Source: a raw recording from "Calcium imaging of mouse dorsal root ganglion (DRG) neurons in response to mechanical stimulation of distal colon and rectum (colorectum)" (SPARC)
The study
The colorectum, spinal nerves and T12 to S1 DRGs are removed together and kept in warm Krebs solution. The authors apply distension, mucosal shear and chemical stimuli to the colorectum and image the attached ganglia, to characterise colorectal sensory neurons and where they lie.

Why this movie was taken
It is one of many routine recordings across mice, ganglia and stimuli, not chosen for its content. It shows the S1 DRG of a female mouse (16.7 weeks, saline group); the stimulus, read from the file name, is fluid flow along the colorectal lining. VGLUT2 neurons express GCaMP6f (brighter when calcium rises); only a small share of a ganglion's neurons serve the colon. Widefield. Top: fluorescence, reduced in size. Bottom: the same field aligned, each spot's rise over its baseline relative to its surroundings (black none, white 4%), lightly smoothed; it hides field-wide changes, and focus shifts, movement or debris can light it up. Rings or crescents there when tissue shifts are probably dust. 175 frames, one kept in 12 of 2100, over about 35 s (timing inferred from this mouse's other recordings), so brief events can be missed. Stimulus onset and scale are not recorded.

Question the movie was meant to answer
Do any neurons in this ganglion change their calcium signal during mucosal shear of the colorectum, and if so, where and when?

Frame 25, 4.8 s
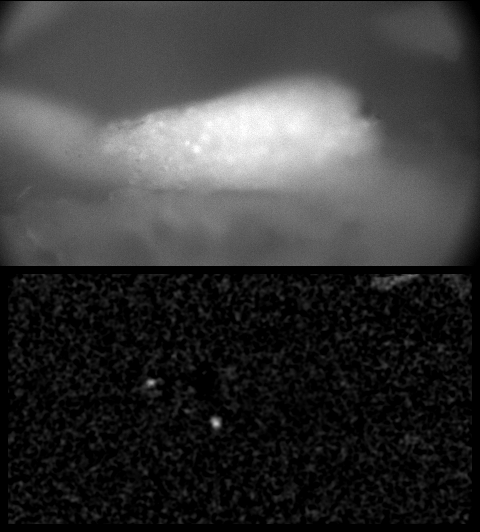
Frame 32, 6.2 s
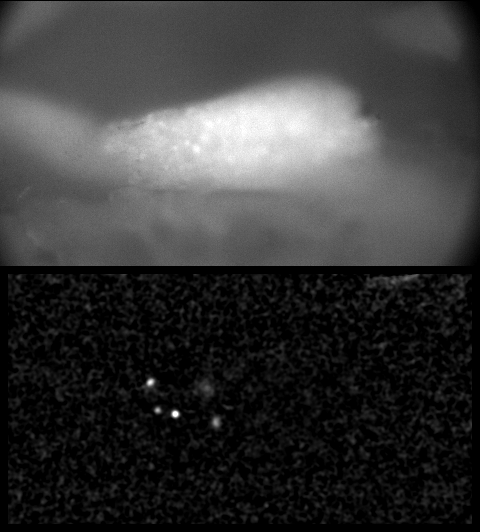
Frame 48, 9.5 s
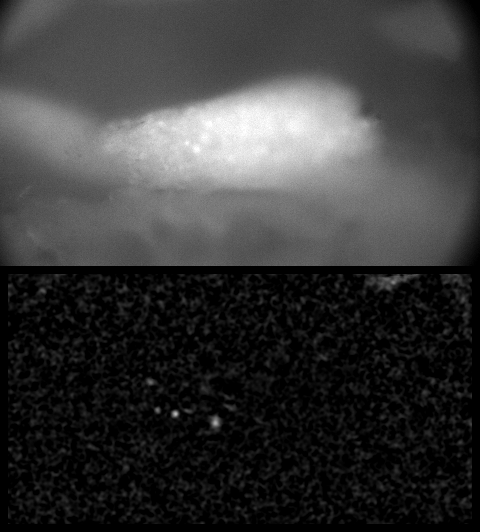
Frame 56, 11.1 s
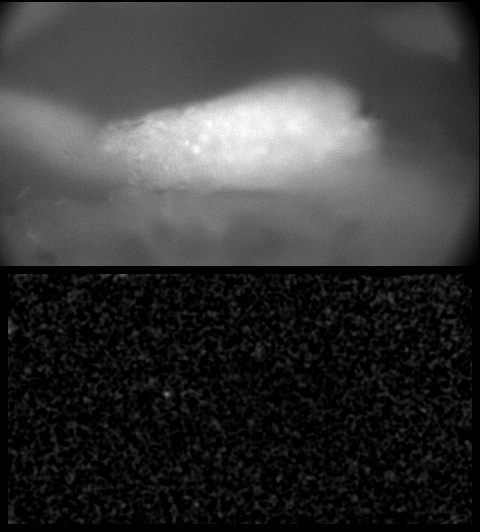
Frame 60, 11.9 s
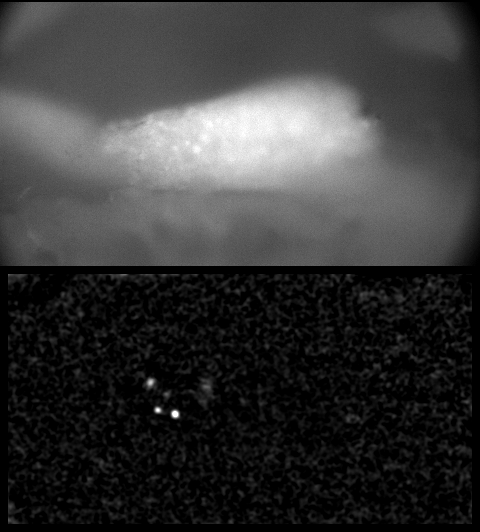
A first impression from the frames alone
Four step-like pulls with matching neural responses suggest graded distension rather than mucosal shear. The frames show four displacements of the ganglion, each about 5 s long, and the strongest cell, the upper cell and the small neighbour are active in all four. The background says the stimulus was read from a file name, with no stimulus record. The earlier notes compared this mouse's other files and found the same stepped pattern in its distension recordings but not in its shear recordings. That the label is wrong is inference. If it is, these are distension-sensitive afferents, and counting them as shear-sensitive would misclassify them. The tissue displacement could also serve as an internal stimulus clock for recordings without logs.

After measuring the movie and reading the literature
"Shear" recording is almost certainly graded colon distension
A mouse nerve-ganglion movie described as showing fluid flow along the colon lining carries the same four-step movement and nerve-cell responses as two colon-stretching recordings from the same ganglion, so its description is probably wrong, perhaps because the "-S" in its file name was misread.

No pressure or flow log was available, and the distension names of the comparison files are themselves only probable. Within that limit, the first reader's proposal that this S1 movie shows graded distension, not mucosal shear, is well supported (about 95%).

In the deposited movie the ganglion is nearly still and the field edge moves instead, by 1.0, 1.8, 2.3 and 3.5 pixels in four steps; in an unregistered distension file the reverse holds. The stack was therefore motion-corrected, and its black rim preserves the original movement. Rebuilt from the rim, that movement has four epochs of about 5 s. One detector finds four epochs in this movie, four in 2 of 2 distension-named files, and 1, 1 and 0 in 3 shear-named files. Shape agrees with the distension files at r = 0.96. The published protocol is distension in four 5-s steps of 15, 30, 45 and 60 mmHg. Against this, two shear files correlate at about 0.58 at longer lags, and the rebuilt step sizes are not monotonic by median because steps 3 and 4 creep back.

Three of three named somata are bright in all four steps, 3-7% above baseline, and lock to the movement better than any time-shifted control. All three repeat in lyr1_2. The strongest does not show a separate third onset in either file, and none grows with step size. Two edge spots also follow the steps and are probably motion. Measurements were made on the deposited panel, so the aligned display could not have produced them; sampling 1 frame in 12 cannot make 5-s steps.

Why the label is wrong is untested. In this ganglion's opened files lyrN_2 behaves as distension and lyrN_3 does not, and "3s-S" elsewhere makes -S redundant if it means shear. I infer that it means stabilised (about 75%). Only 2 of 4 -S files show a rim, and all other listed -S files are shear-named.

The warning about misclassification is too broad. In the in-focus shear file 1 of 3 cells clearly fires at flow onset, 1 weakly and 1 not clearly. The first is a candidate muscular-mucosal afferent, a class that PMC6513768 reports as absent from S1. It is one cell, irregularly active after flow, and a pressure transient would explain it.

The nearest paper opened, PMC7991386, describes the protocol, the motion and its correction, and a caption says Fig 3C plots such shifts. What is left is a correction to one file's description, and a simple check of stimulus identity from residual motion.

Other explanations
Four shear-flow pulses at graded pressure, about 4%. For: the same pressure columns drive both stimuli; two shear files also move the ganglion, and their residual traces correlate with the main displacement at r = 0.58 and 0.57 (lags 7 and 15). Against: 0 of 3 shear-named files have four steps.

Cell signals are motion or registration artefact, about 2% for c1-c3. For: edge spots follow the steps with R2 0.63. Against: compact somata, c1 persisting through a gap without displacement, fading during step 4, and firing in lyr1_3-S with residual motion of at most 0.8 px.

Simultaneous second focal plane of the lyr1_2 trial, about 15% and compatible with distension. For: the rig records two planes at once; fine trace detail correlates at 0.59-0.70. Against: cell lags of 2, 1, 3 frames, unequal step lags, and a different c1 late in the record.

Spontaneous activity, under 1%. For: c1 also fires without displacement. Against: 3 cells lock above every time-shifted control.

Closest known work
PMC7991386 (opened) is nearest: same preparation, 5-s distension steps, motion traces and alignment. Left over: only that this one file's description is probably wrong and that its rim preserves the stimulus timing.

PMC6513768 (opened, keyword passages): same group, protocol and classes, 791 cells. S1 had 19.7% mucosal, 34.8% LT muscular, 45.5% HT muscular and no muscular-mucosal cells. c1 would be muscular-mucosal by their rule.

PMC12859480 (not opened; abstract): uses image positions to correct mislabelled organoid time courses; same general idea, other system.

PMC3791392 (not opened; abstract): stretch-activated firing in colonic afferent endings, not somata.

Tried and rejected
Phase correlation failed on a version error; replaced by subpixel least squares. Tracking the ganglion in the main movie gives no clean steps because it is registered, so displacement was rebuilt from the rim and checked against the field edge. Three of the regions tried as sensor-fixed marks (lower-left, upper-right, right specks) hold or mix tissue features and were not used. The bright top line in later frames is in all six movies and is not a stimulus mark. lyr0 files are out of focus for these somata.

PROJECTION AND EXCERPTING: the aligned bottom panel could create spots when tissue shifts, so all cell measurements use the top (deposited) panel. Reducing the image quantises the rim to whole pixels. Keeping 1 frame in 12 cannot create four 5-s steps but hides onset lags below about 0.2 s and single spikes. The deposited stack's own registration did hide the motion and may add sub-pixel jitter.

AGAINST: the 0.6-px detector only partly captures the long shear plateaus (lyr1_3-S frames 24-26; lyr0_3-S 24-80), and -S files give rim plus residual, so small shear motion is poorly measured. Clustering all files of the mouse was not possible.

